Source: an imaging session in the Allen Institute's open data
# Four VIP interneurons meet new pictures: responses that fade during seated work and return with running

Halfway through this session the mouse stopped doing its job. For 33 minutes it had sat almost motionless, watching pictures it had never seen before and licking for water when one replaced another. Then it all but gave up licking and began to run. The four VIP interneurons recorded in its primary visual cortex had by then lost most of their response to the new pictures, as if the novelty had worn off. Once the mouse was running, three of the four regained their initial strength.

These cells behave as if two things set their activity. The picture determines which cells can respond, and when. A slower influence, partly shared among them and only partly visible in running and the pupil, determines whether they do. Even the effect of repetition is not fixed: one cell weakened to one repeated picture and more than doubled its response to another.

## The cells and the experiment

VIP interneurons are inhibitory cells named for the vasoactive intestinal peptide they make. Other work has shown that they inhibit somatostatin interneurons, which inhibit both pyramidal cells and the VIP cells themselves. Active VIP cells can therefore release the local circuit from inhibition, and they are typically active during locomotion (summarised in Millman et al., 2020, eLife). In the task used here, they are driven by novel pictures but suppressed by familiar ones (Garrett et al., 2020, eLife).

The mouse was a 194-day-old female whose VIP cells carried the calcium indicator GCaMP6f. One plane was imaged, 175 micrometres deep in layer 2/3, and it yielded four well-separated cells, here called A to D. A natural picture flashed for a quarter of a second every three quarters of a second, repeating until it changed to another of eight. Licking after a change earned water, and licking too early postponed the change. About one flash in twenty was omitted. This was the trained animal's first day with these eight pictures, which are named below by their catalogue numbers. Five minutes of grey screen came before and after the hour-long task, and ten showings of a 30-second film ended the session.

A "response" is the fluorescence a flash added, beyond what lingered from earlier activity, as a percentage of resting brightness. That brightness is about nine-tenths background, so the percentages are best used for comparison. Everything measured here describes four cells in one mouse.

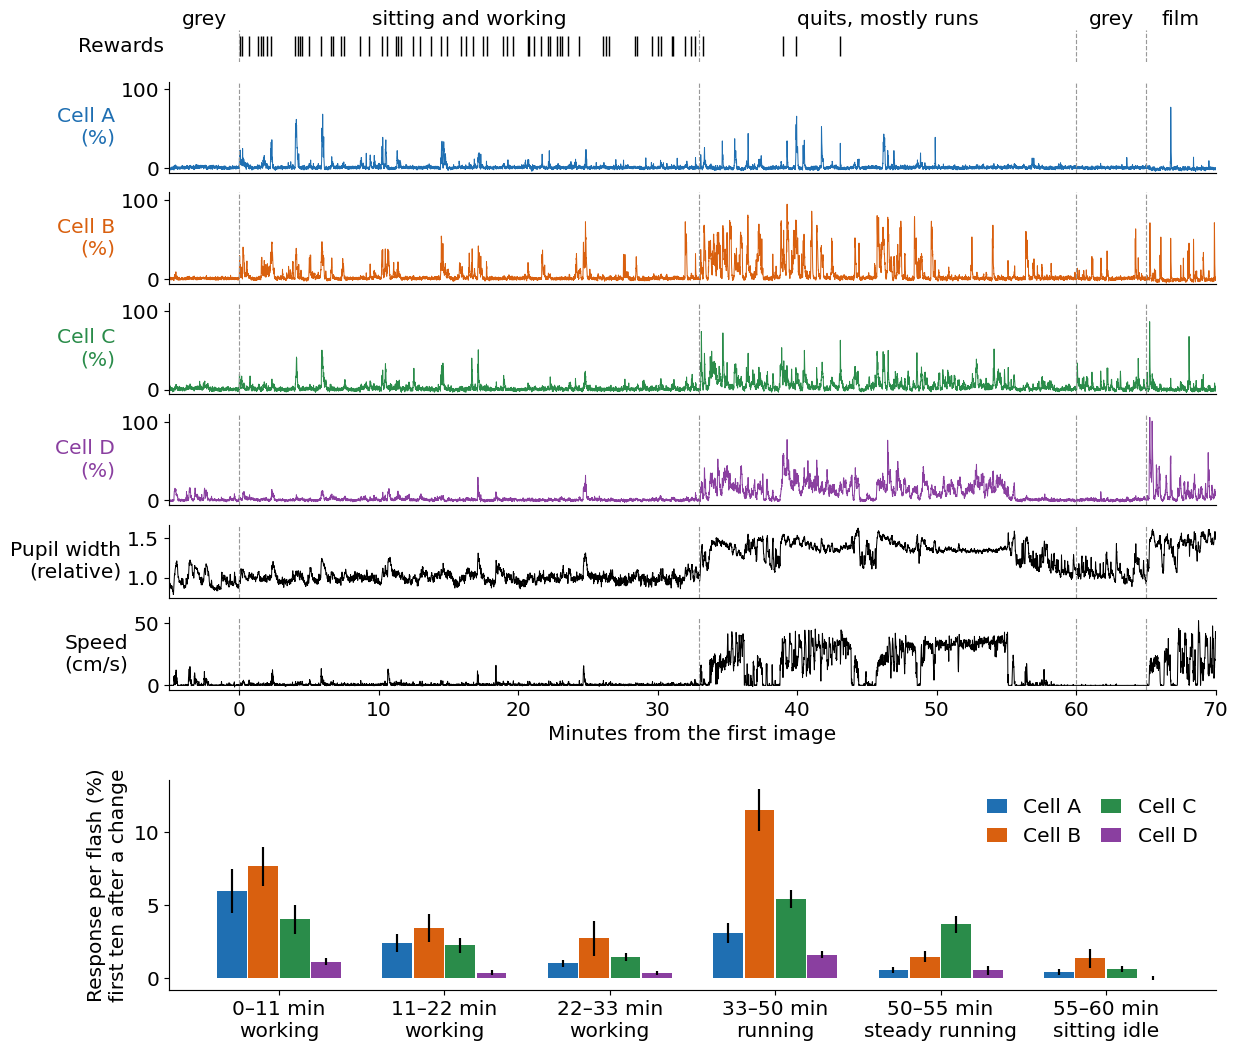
The figure shows the whole session, with mean responses and their standard errors below. While working, the mouse caught 58 of 72 changes and ran during only 2% of flashes. It was an impulsive worker and also licked on 8 of 10 sham changes. A larger comparison shows that it did notice the pictures: three to eight seconds after its last lick, it answered 78% of changes and 34% of ordinary repeats. After minute 33 it caught 3 of 141 changes, ran during 68% of flashes, and had a pupil about a third wider.

## 1. Responses faded while performance held steady

Between the first and last eleven minutes of work, the mean response to the ten flashes that began with each change fell in every cell. It went from 5.9% to 1.0% in cell A, from 7.6% to 2.7% in B, from 4.0% to 1.5% in C, and from 1.1% to 0.3% in D. These are losses of 64 to 83%, and most of the fall had happened by the middle third. Cell B's response to its favourite, image 62, escaped the fade.

The animal's measured state hardly moved. Its hit rate in the three thirds was 81%, 83% and 80%, its mean pupil width was constant to within 1%, and it sat still apart from six brief runs. The decline held in cells A, B and C after allowing for picture, pupil, speed and gaze; in D it became uncertain. The focus probably drifted, because over the hour B and D doubled their resting brightness above background while C lost a third. But brightening and dimming cells both faded, and A, which faded most, barely changed in brightness.

Nor did the cells say much about success. Their responses did not differ reliably between hits and the 14 misses of the working period, although activity over the next five seconds leaned higher after hits. Licking predicted less than 1% of the variation in their responses. Reward activates most VIP cells across cortex during early learning of an auditory task (Szadai et al., 2022, eLife). In this trained mouse, rewards often passed with barely a trace.

The likeliest explanation of the fade is habituation, either of the excitatory inputs carrying these pictures or of a general alerting signal raised by their arrival. Waning thirst could also contribute. Whatever the cause, the mouse could perform equally well with these particular cells much quieter.

## 2. Responses returned with running, then faded as the runs wore on

During running between minutes 33 and 50, cell B's response rose from 2.7% to 11.5%, cell C's from 1.5% to 5.4%, and cell D's from 0.3% to 1.6%. Allowing for the drift in brightness, B and D were back near their starting strength and C was above it. Cell A recovered only partly and less certainly, to 3.1%. The earlier fade had therefore not erased the visual input, and task engagement was not needed for a strong response.

Quitting itself was neither enough nor necessary. When the mouse paused between these runs, cell B fell back to about 3% and A and D to their faded levels; only C stayed partly raised. Conversely, during the six brief runs of the working period, just 43 flashes in all, A, B and C responded about four times as strongly as they did to the same pictures while the mouse sat.

Yet running did not sustain the responses. From minute 50 to 55 the mouse ran steadily and faster than before, at about 32 centimetres per second against 24. Cell B's response collapsed to 1.5% and cell A's to 0.5%, while cell C kept about two thirds of its response. Across the four long runs, cell B averaged 15% per flash in the first minute of a run and 4% once the run was more than two minutes old.

Within running, the eye was a better guide than the legs. With picture and elapsed time accounted for, responses in A, B and C correlated modestly with pupil width (0.11 to 0.22), while speed added almost nothing (−0.04 to −0.08). Gaze also crept sideways as runs went on, and it predicted the responses of A and B about as well as the pupil did. Pupil width is not the whole answer. In the task's last five minutes the mouse sat idle, with a pupil nearly a fifth wider than during work, and all four cells responded about as weakly as they ever did.

In other work, sustained dilation during locomotion accompanies activity in cholinergic axons, and rapid dilation accompanies activity in noradrenergic axons (Reimer et al., 2016, Nature Communications). A plausible reading is that such arousal signals, which were not measured here, lift weakened visual inputs back over threshold, and that this help wanes as a run becomes routine. Alternatively, the drifting gaze may have moved effective parts of the pictures out of view of A and B.

## 3. The cells were selective, and their preferences survived the change of state

Cells A, B and C began to brighten about 90 to 100 milliseconds after a picture appeared, and peaked at 220 to 340 milliseconds. Each responded six to ten times more to its best picture than to its worst. Image 65 was the clear favourite of A and C and the second choice of B, which preferred image 62. Image 63 did little for any of them. All four cells distinguished the pictures better than shuffled picture labels allowed (p < 0.001).

These preferences were much steadier than the size of the response. The eight-picture profiles before and after quitting correlated at 0.90 to 0.92 in A, B and C, but only at about 0.4 in the weakly driven cell D. The signals belonged to the cells: the surrounding tissue responded only 8 to 21% as much as A, B and C, and about 40% as much as D. Tissue movement in time with the flashes was negligible.

VIP cells are usually described as weakly tuned compared with pyramidal cells. Here they were far from a uniform announcement that something new was on the screen. They probably inherit a picture bias from nearby excitatory neurons, which a firing threshold, and perhaps the indicator itself, then sharpens. Their common liking for image 65 could simply reflect what that picture placed in their shared patch of visual field.

## 4. Repetition weakened or strengthened a cell, depending on the picture

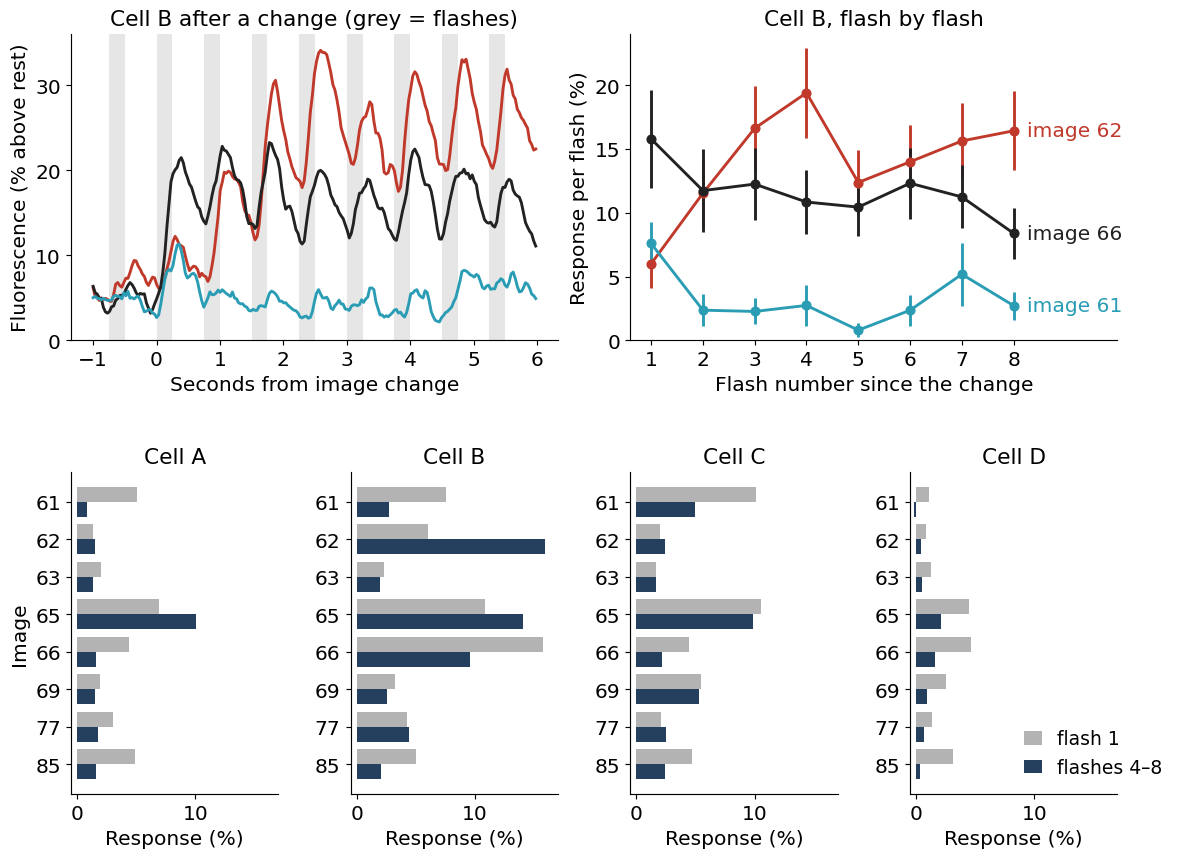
On average, the first flash after a change drew a larger response than the repeat just before it: about three times larger in A, one and a half in B, twice in C and four to five times in D. The average hides a reversal. Cell B answered image 66 at once, with 15.8% on the first flash, and settled to 9.6% over flashes four to eight. To image 61 it fell from 7.6% to 2.7%. To image 62 it started at only 6.0% and climbed to 15.9%, peaking around the fourth flash, more than two seconds after the change.

The climb occurred after 21 of 27 changes to image 62 (p = 0.001), though accumulating calcium may exaggerate its size. It appeared separately while the mouse worked (4.3% to 15.7%) and after it quit (6.8% to 16.0%), and it persisted on trials without reward and on trials without a rapid eye movement. It was also temporary. When image 62 stayed on during work, the response was down to about 5% by flashes 13 to 20 and about 2% by flashes 21 to 40.

Growth was the exception. Of the 32 pairings of cell and picture, 13 weakened with repetition at the usual 5% criterion, and only this one clearly strengthened. But the picture also shaped adaptation in A and C (p = 0.002 and 0.025 against shuffles). Cell C gave about 10% to the first flash of both image 61 and image 65, then halved its response to the former while holding its response to the latter.

VIP cells are known to grow more responsive during seconds of sustained high-contrast stimulation, while most somatostatin cells weaken (Heintz et al., 2022, Nature Communications). This session adds that growth and decline can coexist in one VIP cell. General fatigue of that cell cannot produce both, so the difference probably lies in its inputs. One guess is that image 62 recruits strong excitation together with strong somatostatin inhibition, and that the inhibition tires first. Cell B would then signal most strongly after the mouse had already made its choice, which typically took half a second.

## 5. Responsiveness came in shared bouts lasting seconds

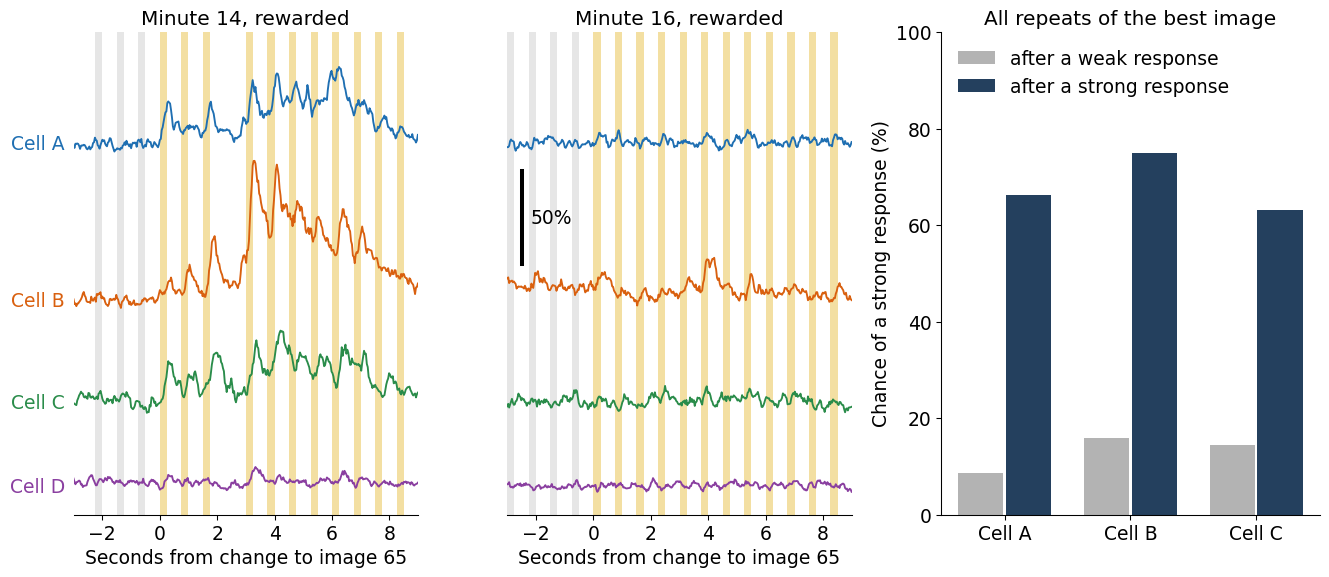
Even a favourite picture usually failed to evoke much. Only 21%, 37% and 31% of best-picture flashes drew a strong response, meaning more than 10%, from cells A, B and C. The successes came in clusters. After a strong response, the next flash of that picture drew another 63 to 75% of the time, where the slow fades and rebound alone would give 35 to 46%. After a weak one, the chance was 9 to 16%. Clustering was also present when the mouse sat still.

The figure shows two successive changes to image 65, chosen for their contrast, with its flashes in yellow. They came 90 seconds apart and both were rewarded. On the first, three cells swelled together for about seven seconds, most strongly after a small movement and an omitted flash. On the second they barely stirred.

Picture, repetition, elapsed time, running, pupil, gaze, licking and tissue movement together predicted about 20 to 40% of the response variation in A, B and C on held-out trials, and less than a tenth in D. What remained was still shared. It correlated at about 0.3 between pairs of A, B and C, and at 0.14 to 0.21 between them and D, where time-shifted records gave a mean of no more than about 0.02. Removing the surrounding tissue's signal in full lowered the mean correlation only from 0.24 to 0.20. In A, B and C these unexplained swings were still evident three seconds later and almost gone after nine.

Mutual inhibition between VIP and somatostatin cells could produce such bouts, because whichever side gains a small advantage suppresses its opponent. A common fluctuating input from elsewhere, including arousal that the pupil does not reveal, would look much the same. Four cells cannot decide between these accounts.

## 6. A missing picture left a gap in activity, but did not end a bout

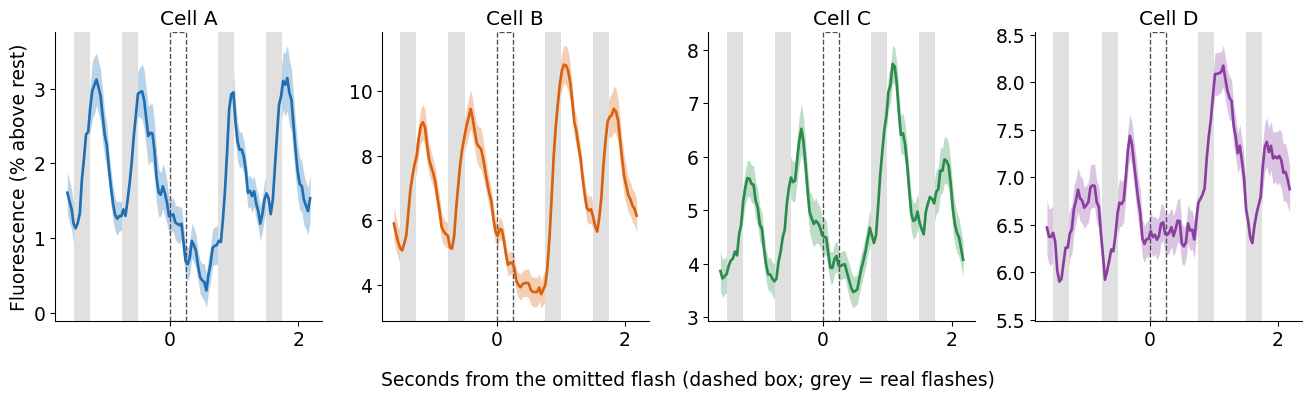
With familiar pictures, VIP cells are known to ramp up when an expected flash fails to come; with novel pictures they do little (Garrett et al., 2020). These cells followed the novel pattern, although the mouse had met omissions in six earlier sessions. Over 188 well-separated omissions, no cell climbed appreciably above its starting level before the next flash. Cells A, B and C dimmed, with a small late recovery in C, and D stayed flat.

The returning picture then drew a larger response than the one before the gap in three cells: 7.5% against 4.9% in B, 4.0% against 3.0% in C, and 1.6% against 0.4% in D (each p < 0.001). Cell A was unchanged. The boost was gone one flash later. Recovery of adapted inputs during the longer grey interval could explain it, without invoking surprise.

Omissions also reveal what a bout is. On 31 occasions a flash was dropped while cell B was strongly active. Its brightness sank through the gap, from about 40% above rest to 13%, with no fresh transient. Yet the returning picture drew a response of 23%, matching the 22% before the gap. What lasts for seconds is apparently a readiness to be driven, with each picture still supplying the drive.

## 7. One cell followed locomotion, at a level set by the scene

Cell D resembled the textbook VIP cell more than its neighbours did. Its flash responses were small and began later, at 150 to 200 milliseconds, but its sustained brightness stood 19% above rest during running, against 1% during seated work. Running predicted 63% of the variation in its activity level on held-out trials, compared with 3 to 24% for the others. In the short runs on the opening grey screen it rose by 10%, while they rose by 1 to 3%. During the steady run in which cell B's responses collapsed, D stayed at 17%.

The pictures moved this running level both ways. It was 28% while image 66 repeated, 16 to 18% for six others, and 10% for image 85, which lowered it relative to the pictures before and after on all 15 occasions.

Cell D also followed the film most faithfully. Its time course correlated at 0.53 between showings, against 0.04 to 0.14 for the other three, and at 0.47 after allowing for speed and pupil. Counting only moments of running, at nearly the same mean speed of 20 to 21 centimetres per second, it stood at 29% during one late passage and under 4% during an early one. The early passage thus seems to have cancelled most of its usual running activity.

Other work shows that VIP cells respond to low-contrast motion in one direction and are suppressed by other directions and contrasts (Millman et al., 2020). Cell D probably receives a steady locomotion-related drive that some scenes reinforce and others oppose through inhibition. Whether it belongs to a different VIP subtype from the other three is unknown.

## What this suggests about the circuit

In this small patch of cortex, VIP activity did not reduce to novelty, running or attention to the task. Three cells passed on particular pictures during shared windows of readiness, and a fourth mainly followed locomotion, subject to what was on the screen. If these cells release pyramidal neurons from inhibition, as VIP cells generally do, that release would be selective for the picture, intermittent over seconds, and quick to dwindle over minutes in unchanging circumstances. Unless gaze explains the second, the two fades, during steady work and steady running, suggest that fresh arousal matters more to cells A and B than any lasting state. That is a hypothesis drawn from one animal and one change of heart.

